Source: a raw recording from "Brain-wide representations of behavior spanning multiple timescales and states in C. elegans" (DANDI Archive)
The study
The authors record calcium across the head neurons of freely crawling adult C. elegans with locomotion and feeding, asking how neurons represent behaviour, over which timescales, and how this depends on the animal's state.

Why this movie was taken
It is one of 38 worms, not chosen for what it shows. Some animals, including this young adult (NeuroPAL strain SWF702), received one brief infrared-laser heat pulse, here at about 16 s (about frame 27): about 10 C of warming for 1 s, gone within 3 s. Spots are neuronal nuclei, not identified. Left: GCaMP (brighter with calcium) as recorded, turning with the head. Top right: the same, centred and rotated to hold the head roughly still. Bottom right: calcium-insensitive red nuclear markers, aligned alike; changes shared with this panel are motion or focus. 100 volumes, about 0.6 s apart, 0 to 59.55 s, cut from about 16 min. Pixels 0.36 µm. Maximum projection over depth, so nuclei overlap; lightly smoothed; fixed contrast per channel; no bleaching correction; fast movement smears nuclei; the view may be rotated or mirrored. Behaviour was measured with a separate camera.

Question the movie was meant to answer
Does activity of head neurons change over the minute, in which nuclei and when, relative to the heat pulse and the animal's movement?

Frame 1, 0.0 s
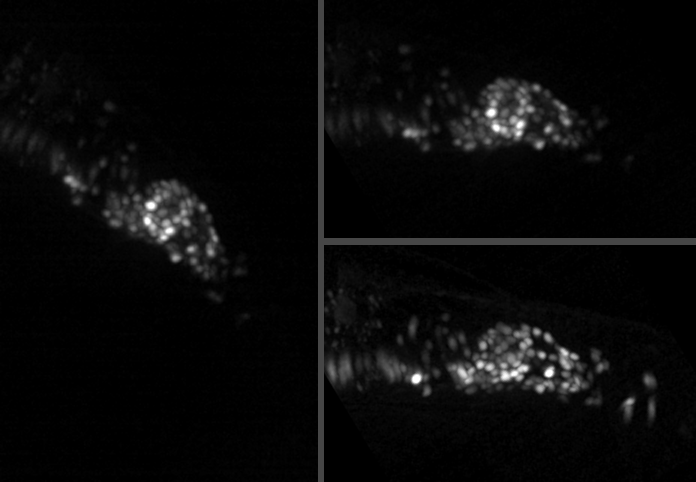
The head nervous system of this adult worm is at its pre-stimulus baseline, about 16 s before the heat pulse. Its neurons are packed into ganglia around the nerve ring, the main synaptic neuropil, which encircles the pharynx. Here they form the dense cluster of nuclei, with sparser nuclei toward the nose and a trail running back into the body, probably including anterior ventral cord neurons.

In other work, sensory neurons such as AFD report temperature, interneurons integrate it with ongoing state, and command and motor neurons set forward crawling, reversals, turns and head bending. Calcium enters active neurons and brightens GCaMP, though nuclear signals lag electrical activity and decay over seconds. The brief warming tests whether a noxious-like input switches this network from one motor state to another, and how long the change lasts.

GCaMP is already uneven: a handful of nuclei in the middle and rear of the cluster outshine their neighbours, while the brightest nuclei in the red reference, one behind the cluster and one in its front part, are not the brightest in GCaMP. Some neurons may therefore hold high calcium, but expression also differs between cells, so only changes over time will show activity. One frame cannot reveal whether the worm is crawling forward or reversing.

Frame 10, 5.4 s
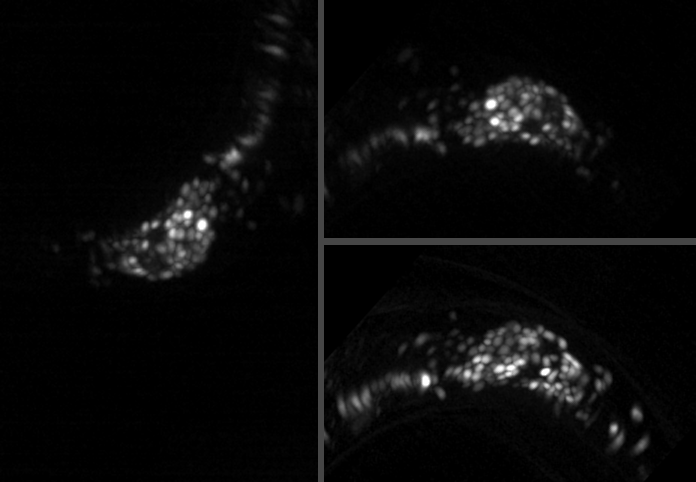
The worm is swinging its head rhythmically before the heat pulse. Its head curves toward the side carrying the nuclear trail (ventral, if this is the ventral cord) by 1.2 s, straightens, bends slightly the other way at 2.4 s, then returns to a stronger trail-side bend by 5.4 s. Cycles of about 4 s fit crawling undulation, and the separate behaviour record gives forward travel at about 0.1 mm/s. In other work, head motor neurons such as SMD and RMD drive these bends by alternately contracting opposing muscles.

Despite this movement, two neurons at the rear of the dense cluster remain the brightest in GCaMP throughout, without matching prominence in the red reference, so they probably hold steady calcium rather than following each bend. Several mid-cluster neurons near the trail side dim in GCaMP by roughly a fifth between the first seconds and 5.4 s, while red nuclei at the same sites stay steady once the bend is allowed for. Their calcium is therefore probably falling slowly during forward crawling.

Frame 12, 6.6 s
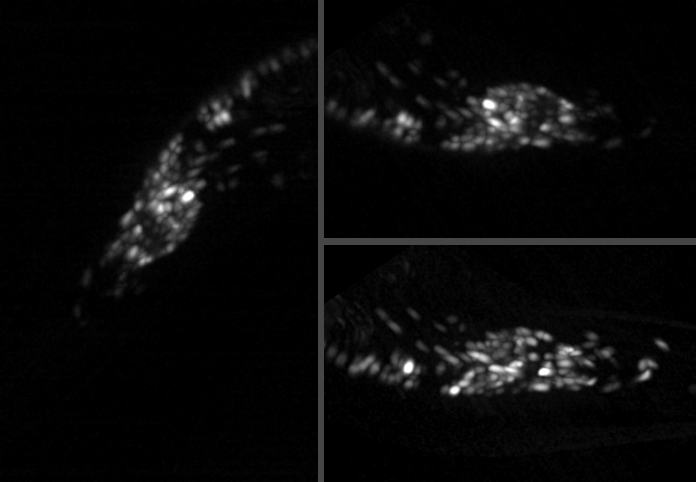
The worm has swung its head and neck from one bend to the opposite one, still about 10 s before the heat pulse. The strong trail-side bend relaxes to nearly straight by 6.0 s, and by 6.6 s the region behind the dense cluster curves the other way. This takes about 1.2 s, as the earlier swing did, but the counterbend is deeper. Nuclei of the trail, bunched on the inside of the earlier bend, now lie spread along the outside, as expected if muscles on that side relax while the opposing ones shorten.

No neuron shows a convincing calcium change with the swing. The outermost of the two brightest rear neurons stays bright in GCaMP through both bends, supporting activity that does not follow each bend. Its companion looks weaker and drawn out at 6.6 s, but red nuclei are stretched similarly, so motion probably spreads its light. The mid-cluster neurons keep their lowered GCaMP as the bend reverses, so their fall is unlikely to be an overlap effect of one pose.

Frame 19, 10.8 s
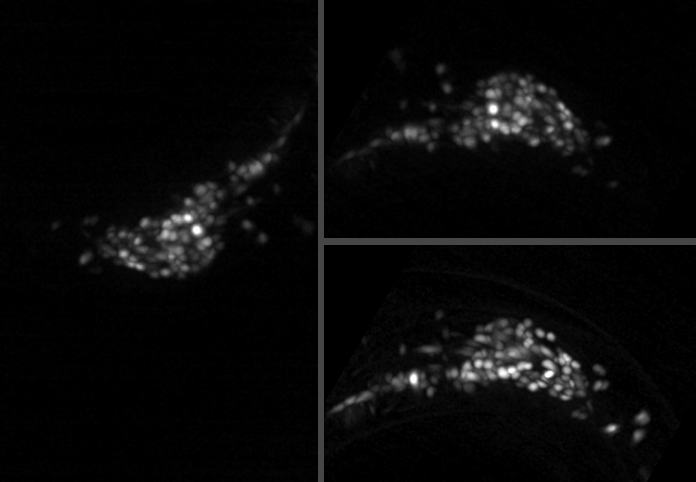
The worm is completing another undulation, still about 5 s before the heat pulse, and the bend appears to move backward along the body. The nose region already curves toward the trail side by 7.8 s. The neck is straight by 8.4 s, curves the same way by 9.6 s and is strongly bent at 10.8 s. In other work, bends starting at the nose and passing toward the tail accompany forward crawling, so this favours forward movement, though travel is not visible. The return takes about 4 s against 1.2 s for the outward swing, so the rhythm is uneven.

Both bright rear neurons remain prominent in GCaMP through the bend. The companion is compact and bright again at 7.8 s, supporting motion as the cause of its apparent weakening. Just behind the main cluster, a trail group gradually dims in GCaMP while its brightest red nucleus persists. Calcium may be falling there, perhaps with the bend, but changing nuclear overlap could also explain it.

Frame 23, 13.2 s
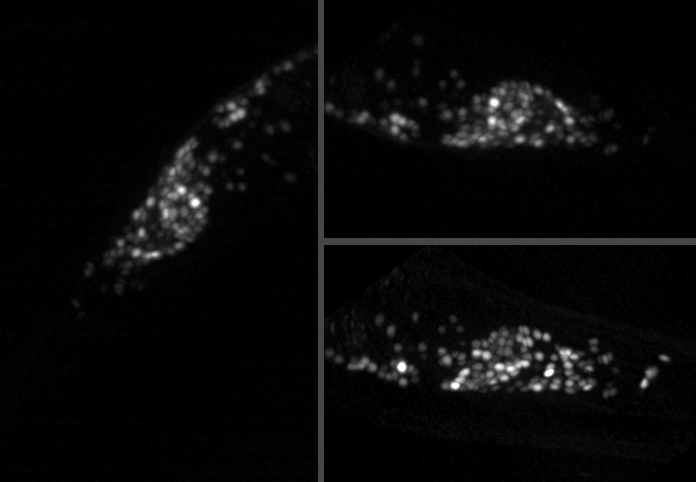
The worm again swings out of its strong trail-side bend into the opposite one, with about 3 s left before the heat pulse. The neck straightens by 11.4 s and counterbends by 12.0 s, repeating the 1.2 s swing after 5.4 s. It then stays counterbent through 13.2 s while the whole head turns. The two trail-side peaks are about 5.4 s apart, so this looks like the same alternation of muscle drive in an ongoing, slightly irregular rhythm.

The trail group behind the main cluster separates again into distinct, fairly bright GCaMP nuclei once the neck straightens. This weakens the idea of a lasting calcium fall there; crowding probably explains the dimming, though bend-linked activity remains possible. In the front part, on the side opposite the trail, one neuron brightens by about a quarter in GCaMP while its red signal stays level, so a modest calcium rise is possible during the counterbend. The outermost bright rear neuron stays strongly bright through this bend as well. Its companion drops by roughly a fifth from 11.4 s with no loss in red, so the two no longer behave alike.

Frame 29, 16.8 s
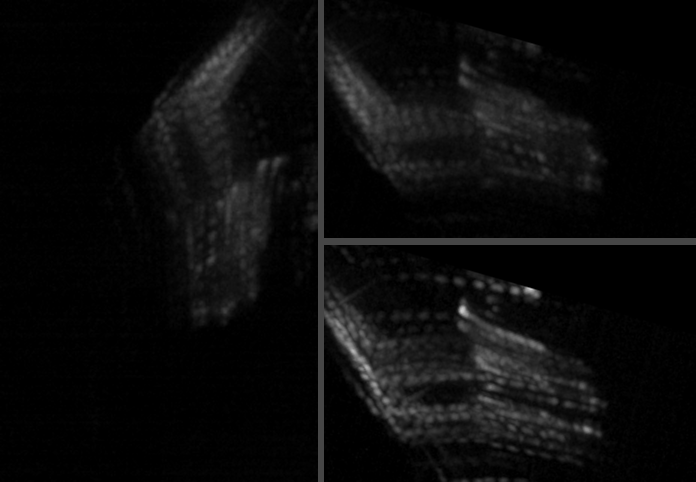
The worm breaks off forward crawling and reverses as the heat pulse arrives. The behaviour record, still showing net forward travel of about 0.06 mm/s up to 15 s, counts a reversal from 16.2 s. Noxious heat at the head evokes just this withdrawal in other work (PMC3703451), sensed by AFD and FLP neurons (PMC3308950). At 14.4 s the head had already lurched along its own axis, shifting tailward in the raw view, and then held an almost straight posture to 15.6 s. That could be a very brief backing or a tracking step. At 16.2 s the front of the head sweeps sideways, and by 16.8 s every nucleus is drawn into a repeated track in both channels.

One rear neuron loses calcium before the heat: the companion of the outermost one has lost about a quarter of its GCaMP by 15.6 s, with steady red. The outermost neuron stays bright to 16.2 s. Head-wide GCaMP drops by nearly 30% at 16.2 s against about 10% in red. Two other heated worms show a similar brief relative dip at the pulse and two unheated ones do not, so warming probably dims the indicator itself. At 16.8 s no individual neuron's calcium is readable.

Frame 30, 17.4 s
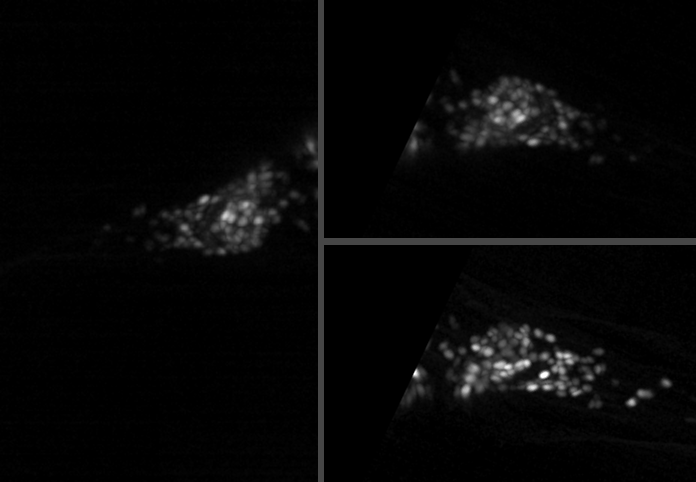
The worm has come out of the fastest part of its response but is still reversing by the behaviour record. About 1 s after the pulse, while some warming may remain, its nuclei are compact again instead of being drawn into tracks. The violent phase therefore lasted roughly one volume. The head now lies displaced and turned in the raw view, with the trail behind the cluster cut off by the field edge, as a rapid withdrawal would leave it, though stage tracking may contribute.

The active set has already changed. GCaMP shows no surge across the head. The outermost rear neuron, bright until 16.2 s, has lost about half its signal, and two front-part neurons have fallen to about half their earlier level or less: the one that carries the brightest red marker there, and one on the side opposite the trail. Red at these sites is nearly unchanged. Several mid-cluster neurons are now the brightest. This is what a switch of motor state should look like, with neurons favoured in forward crawling falling silent at once.

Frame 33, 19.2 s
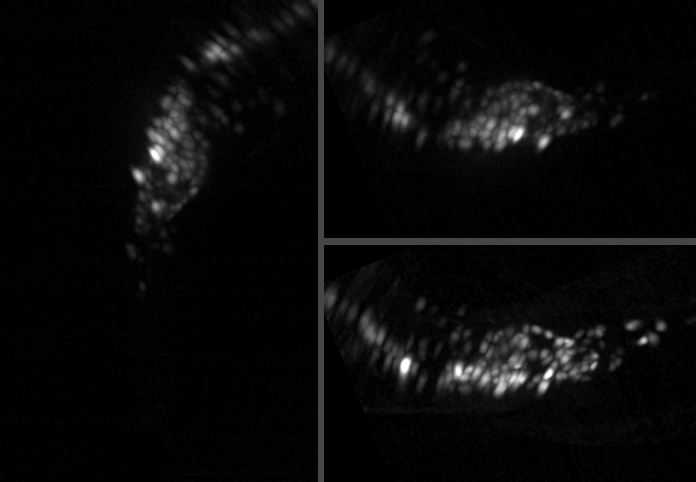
The worm keeps reversing through large bends about 2 to 3 s after the pulse, as the warming fades. It curls more strongly toward the trail side by 18.0 s, is nearly straight at 18.6 s and has counterbent by 19.2 s. That 1.2 s swing matches those before the pulse, so the bending muscles alternate again. The neck starts the counterbend at 18.6 s while the nose still points trail-side. This neck-first order fits the backward crawling in the behaviour record, since bends start at the nose in forward crawling.

Calcium rises in a few neurons. One at the trail-side edge of the front cluster, dim but visible before the pulse, brightens steadily in GCaMP from about 18 s, and a mid-cluster neuron becomes the brightest by 19.2 s and reaches the top of the display range. Red at these sites does not rise with them. No rear neuron dominates as before the pulse. Reversal neurons such as AVA are candidates for the rising pair, but these cells are unidentified.

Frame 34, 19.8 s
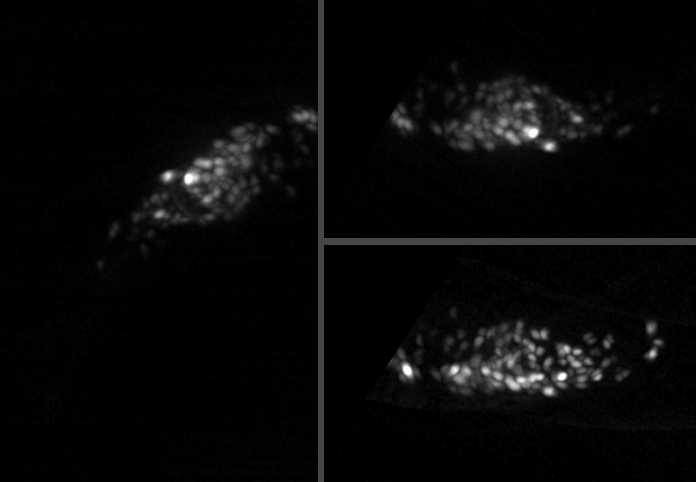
The worm relaxes its counterbend while still backing, and its head and neck are almost straight within 0.6 s, about 3.5 s after the pulse. The head swings round in the raw view while the neck shifts toward the tailward field edge, consistent with the recorded reversal.

The straighter pose loosens the crowding, making this a useful test of the calcium rises. The mid-cluster neuron is still the brightest in GCaMP, compact and intense, and the neuron at the trail-side edge of the front cluster is brighter still than at 19.2 s. Overlap is therefore unlikely, and both neurons hold raised calcium through the bend change, outlasting the brief warming. This suits a sustained motor command or lingering sensory response better than bend-by-bend drive. The opposite change also persists. No rear neuron regains its earlier dominance, and the front-part neuron with the brightest red marker keeps only about a third to a half of its earlier GCaMP. Most other neurons show no clear change.

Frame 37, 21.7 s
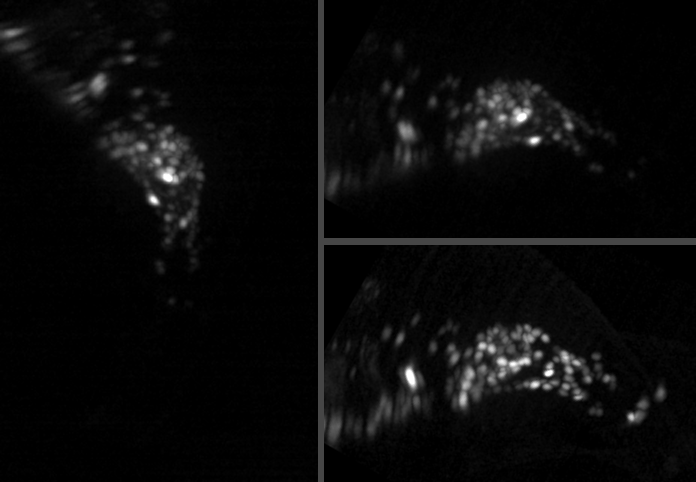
The worm goes from nearly straight into a deep trail-side bend, about 4 to 5.5 s after the pulse, within its continuing reversal. The neck begins curving by 21.1 s, and by 21.7 s the body behind it lies on the other side of the head in the raw view. Nuclei behind the main cluster streak sideways in both channels while head nuclei stay compact, so the body is sweeping faster than the head. The behaviour record still counts this as backing, so the worm is reversing through a curve rather than already turning forward.

The mid-cluster neuron and the neuron at the trail-side front edge stay the brightest in GCaMP as the head pose reverses its crowding. The front-edge cell keeps climbing, nearly doubling since 17.4 s while its red stays level, which is a ramp through the reversal rather than a response to the 1 s of heat. The bright spot behind the cluster coincides with the brightest red nucleus, so it need not signify activity.

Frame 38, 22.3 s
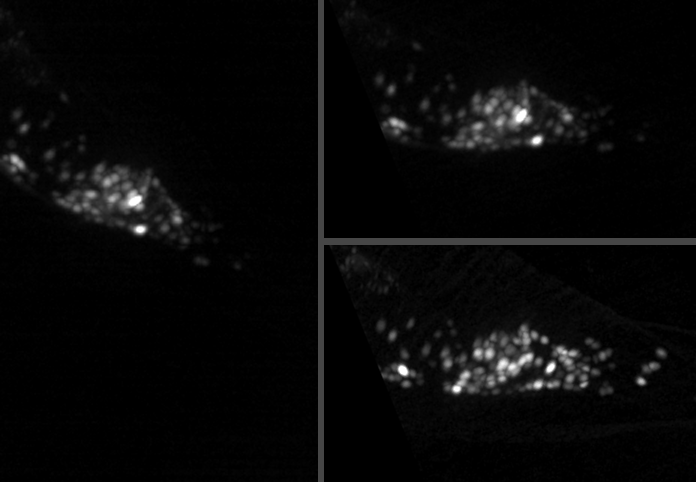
The worm unwinds its deep trail-side bend within one volume, about 6 s after the pulse, so the bending muscles are still switching quickly during the reversal. Head and neck are now almost straight and both have rotated in the raw view, so this is more than a flick of the nose. Nuclei behind the cluster are compact again, showing that the fast body sweep has slowed, and they have shifted to the tailward field edge, as the recorded backing predicts.

The mid-cluster neuron and the one at the trail-side front edge remain clearly the brightest in GCaMP as the bend opens. Red nuclei at these sites are not comparably dominant, so calcium stays high in both cells through opposite phases of bending. This favours a persistent motor or arousal state over a bend-locked signal, although a slowly decaying sensor could outlast briefer activity. The rear pair and the front-part neuron with the brightest red marker are still low, and no new neuron clearly joins the active pair.

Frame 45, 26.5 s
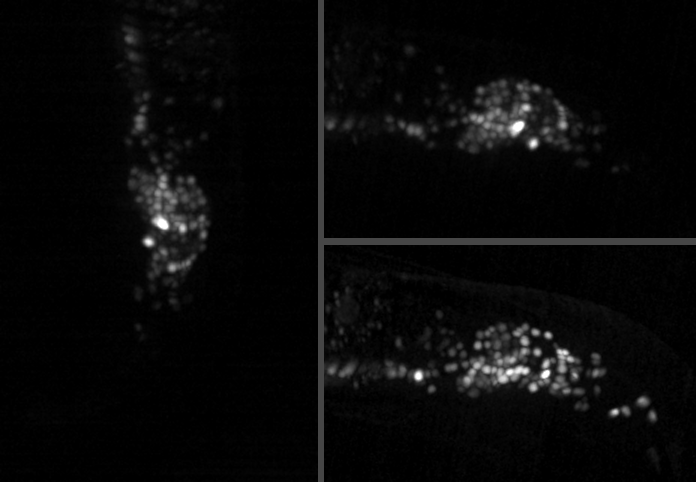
The worm ends its reversal and resumes forward crawling, about 9 s after the pulse. Head and neck barely change until 22.9 s, then the neck counterbends away from the trail side, most deeply at about 24.1 s. By 25.3 s, when the behaviour record ends the reversal, the nose has switched to the trail side while the neck is still counterbent, and by 26.5 s the neck is straight behind the bent nose. This nose-first order is the opposite of that seen at 18.6 s, as expected for renewed forward waves.

The front-part neuron with the brightest red marker, low since the pulse, begins to recover in GCaMP from about 24.7 s and has doubled by 26.5 s, so it follows the change of direction closely. The mid-cluster and trail-side front-edge neurons do not fall yet. Both stay bright through 26.5 s, and the front-edge cell only looks smaller as the head changes pose. Because nuclear calcium signals decay over seconds, this short overlap with forward movement does not exclude reversal-command neurons such as AVA. The rear pair is still dim.

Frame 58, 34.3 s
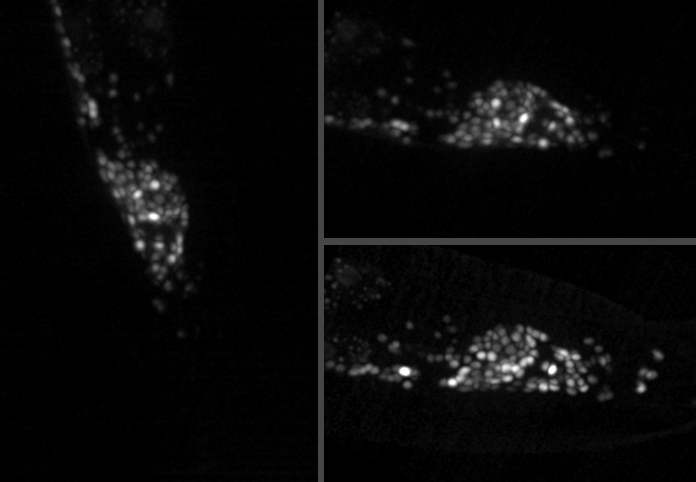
The head network returns to its forward-crawling activity pattern as the worm crawls forward with gentler bends, 10 to 18 s after the pulse. After a counterbend at 27.7 to 28.9 s that swings the head round, the neck is nearly straight by 30.1 s and bends little afterwards.

The pair that was active in the reversal fades. The trail-side front-edge neuron declines steadily from about 28 s and has lost about 40% by 34.3 s. The mid-cluster neuron stays at the top of the display range to about 30 s, which hides its early course, then shrinks slightly but remains the brightest. Red nuclei do not fade in parallel, which favours falling calcium.

As they fade, two neurons farther back in the cluster rise from about 29 s and stand out by 31.9 s, without matching dominance in red. They sit at the same places among their red neighbours as the rear pair that was bright before the pulse, so they are probably the same cells. The front-part neuron with the brightest red marker had already regained its earlier level by about 28 s. The forward-associated set thus returns in steps over several seconds, long after the warming has gone.

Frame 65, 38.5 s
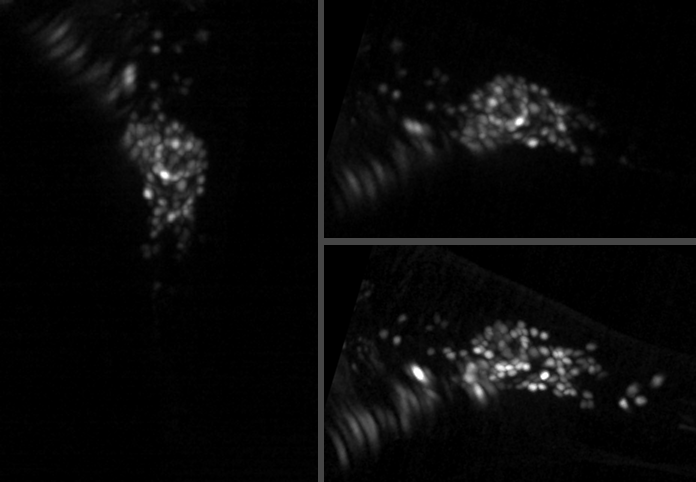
The worm starts a spontaneous reversal, about 21 s after the pulse and long after the warming has gone. At 36.7 s every head nucleus streaks along the body axis in both channels, and the behaviour record begins a reversal at that moment. The head then shifts tailward in a slight counterbend at 37.3 s, straightens while turning by 37.9 s, and bends deeply toward the trail side by 38.5 s. Nuclei behind the cluster streak then while head nuclei stay fairly compact, as at 21.7 s, so the body is again sweeping faster than the head.

The rear pair stays bright in GCaMP to 36.1 s and falls with the onset of backing. One of the two fades by 37.3 s and the other by 37.9 s, and the front-part neuron with the brightest red marker also dims. The mid-cluster neuron again dominates, and the trail-side front-edge neuron begins to rise by 38.5 s. This repeats the post-heat switch without heat, so these cells follow motor state rather than temperature itself.

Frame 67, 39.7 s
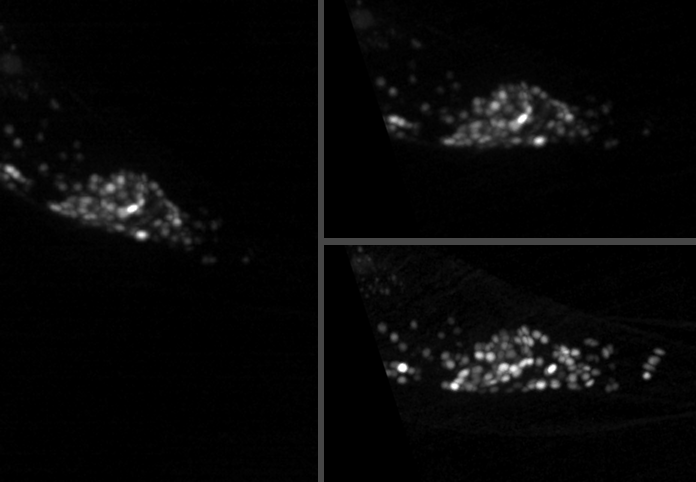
The worm unwinds its deep trail-side bend within about 1.2 s while still reversing, repeating the motor sequence of 21 to 22 s, but now without any heat. The head and neck are nearly straight at 39.1 s and straight by 39.7 s. In the raw view the head rotates into line with the body behind it and shifts tailward, as if being drawn back along the body's path, in agreement with the recorded reversal.

The mid-cluster neuron stays the brightest in GCaMP, and the trail-side front-edge neuron brightens over the three volumes to become a clear second, while red at its site stays level. Neither rear neuron regains its dominance, and the front-part neuron with the brightest red marker keeps dimming. Seeing the same pair climb and the same cells fall during a second reversal, some 23 s after the pulse, ties these changes to backward crawling and weakens a purely thermal or slowly decaying sensory explanation.

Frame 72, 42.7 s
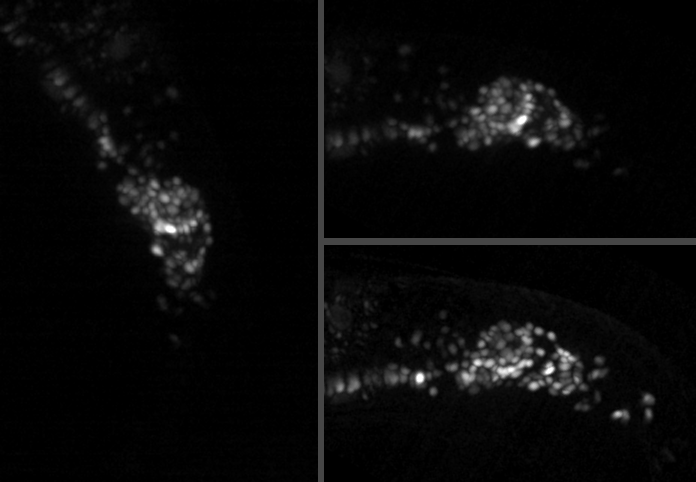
The worm ends its spontaneous reversal and resumes forward movement, steering toward the trail side. The neck counterbends through 40.9 s, with the nerve-cord trail on the outside of the curve. The nose switches to the trail side at 41.5 s, when the behaviour record ends the reversal, while the neck is still counterbent. By 42.1 to 42.7 s the neck is nearly straight behind a strongly bent nose. This nose-first order matches that seen at 25.3 s, and in the raw view the head advances noseward while more body enters.

The trail-side front-edge neuron is strongest in GCaMP at 40.3 to 40.9 s, then dims from 41.5 s as travel turns forward. Its calcium is probably falling as reversal drive ends, though part of the sudden drop at 41.5 s is shared with red and so is pose. The mid-cluster neuron stays brightest, again outlasting its partner, so it probably follows a longer-lasting state. The rear pair and the front-part neuron with the brightest red marker have not recovered, so the return to the forward-crawling activity pattern lags behind the movement.

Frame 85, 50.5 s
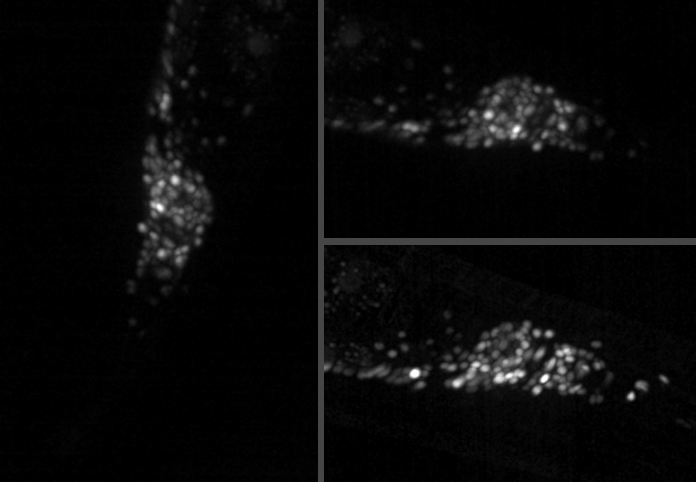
The worm completes a reorientation and then crawls forward with gentler bending, about 27 to 34 s after the pulse. Its head and visible body rotate toward the trail side from 42.7 to 45.1 s, then swing partly back by 46.9 s. From there the neck stays almost straight, with only small changes in nose bend. This would fit a ventral turn after the reversal, if the trail is ventral. In other work a heat-evoked reversal is likewise followed by a turn and renewed forward movement (PMC3703451).

The activity pattern shifts with it. The trail-side front-edge neuron keeps fading in GCaMP. One neuron farther back stands out by 45.1 s and a second by 46.9 s, at the places of the pre-pulse rear pair and without matching prominence in red. The outermost of them persists to 50.5 s, whereas its companion fades by about a quarter after its peak near 47 s. The front-part neuron with the brightest red marker also recovers from about 44 to 46 s. The mid-cluster neuron weakens only slightly and still leads. This repeats the 28 to 34 s sequence without fresh heat, so these neurons track alternating motor states.

